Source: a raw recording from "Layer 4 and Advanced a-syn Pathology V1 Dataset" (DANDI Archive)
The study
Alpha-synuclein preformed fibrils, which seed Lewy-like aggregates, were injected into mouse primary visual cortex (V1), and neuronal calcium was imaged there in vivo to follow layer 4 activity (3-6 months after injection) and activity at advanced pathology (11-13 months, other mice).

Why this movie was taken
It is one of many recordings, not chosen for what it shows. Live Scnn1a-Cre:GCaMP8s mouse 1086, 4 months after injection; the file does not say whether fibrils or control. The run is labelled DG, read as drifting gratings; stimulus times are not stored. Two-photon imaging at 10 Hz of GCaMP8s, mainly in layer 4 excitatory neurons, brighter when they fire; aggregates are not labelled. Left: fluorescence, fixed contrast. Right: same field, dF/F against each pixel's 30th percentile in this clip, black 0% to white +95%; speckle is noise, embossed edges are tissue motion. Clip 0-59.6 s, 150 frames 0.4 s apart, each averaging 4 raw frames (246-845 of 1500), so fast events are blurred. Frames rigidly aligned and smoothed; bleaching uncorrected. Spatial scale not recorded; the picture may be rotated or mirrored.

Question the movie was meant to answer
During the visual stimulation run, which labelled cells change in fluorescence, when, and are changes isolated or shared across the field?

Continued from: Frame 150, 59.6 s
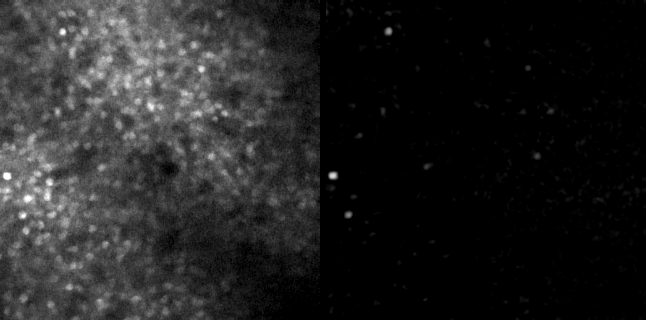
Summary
Layer 4 excitatory neurons turn thalamic and local input into spikes; calcium entry then brightens GCaMP8s, which fades as firing slows and calcium clears. Firing was sparse and changed hands. At 0-8 s, scattered neurons rose and fell at staggered times. Around 14.8-15.6 s, activity passed from the brightest cluster to the other patch. A cluster neuron and its neighbour rose together at 18.4 s and again at 22.0 s; the neighbour fell by 23.6 s, while the first stayed raised until about 35 s. A third, adjoining neuron dominated from 38.8 s. A loose group around and below the cluster was active at 40-48 s, a flank pair from 48.8 s, and two cluster neurons from 54.8 s. By 59.6 s few raised neurons remained. Beneath this, diffuse signal rose and fell field-wide about every 4 s, probably neuropil input paced by the gratings, with tissue motion added at times. The long responses probably reflect repeated spiking, although spikes were not measured.

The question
The movie answers most of this. Somatic changes are mostly isolated or confined to small groups: a few scattered cells at 7.6 s, an adjoining pair plus a distant neuron at 22.4 s, a loose group at 47.2 s, and a few separated cells at 59.6 s. They last from under a second to over ten seconds. Diffuse changes are shared across the field and recur with a 4.0 s period, which carries about a third of their variance after slow drift is removed. The same period appears in a second stimulation run from this mouse but not in its spontaneous run, so visual drive is the likely cause; in layer 2/3, neuropil responds to gratings more reliably than nearby somata [PMC5519560]. Somatic onsets also favour the rising part of this cycle, but only modestly. A stimulus-locked focus shift is not excluded, and motion makes some onsets provisional (31.2-32.0, 54.0 s). Without stimulus times or group identity, neither the tuning of single cells nor a fibril effect can be established.

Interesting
First, some neurons stay bright for many seconds, notably the cluster neuron from 18.4 s and a flank neuron from 48.8 s. Both outlast several 4 s cycles, so one grating cannot explain them. This could mean sustained drive, high excitability or slow calcium clearance. Long responses also occur in the spontaneous run, so they need not be visual. I am confident of the persistence, not its cause; cell-attached recording with imaging, compared between fibril and control mice, would test it.

Second, three touching cluster neurons fire in different combinations: the first two at 18.4 and 22.0 s, the last two briefly at 38.8 s, then the third alone. This could mean partly shared input with different tuning. I am fairly sure they separate, less sure why; repeated, timed gratings with neuropil and focus correction would test tuning.

Third, small groups recur. The flank pair brightens together at 34.8-35.2, 38.4-38.8 and from 48.8 s, and two cluster neurons at 46-47 and from 54.8 s, possibly as ensembles with common input. I am confident of these recurrences but not of their cause. I am less sure of the margin somata that return at 29-31 s, because returning focus could mimic it. Volumetric imaging, shuffled-timing statistics, and pupil and running records would separate focus, chance, stimulus and arousal.

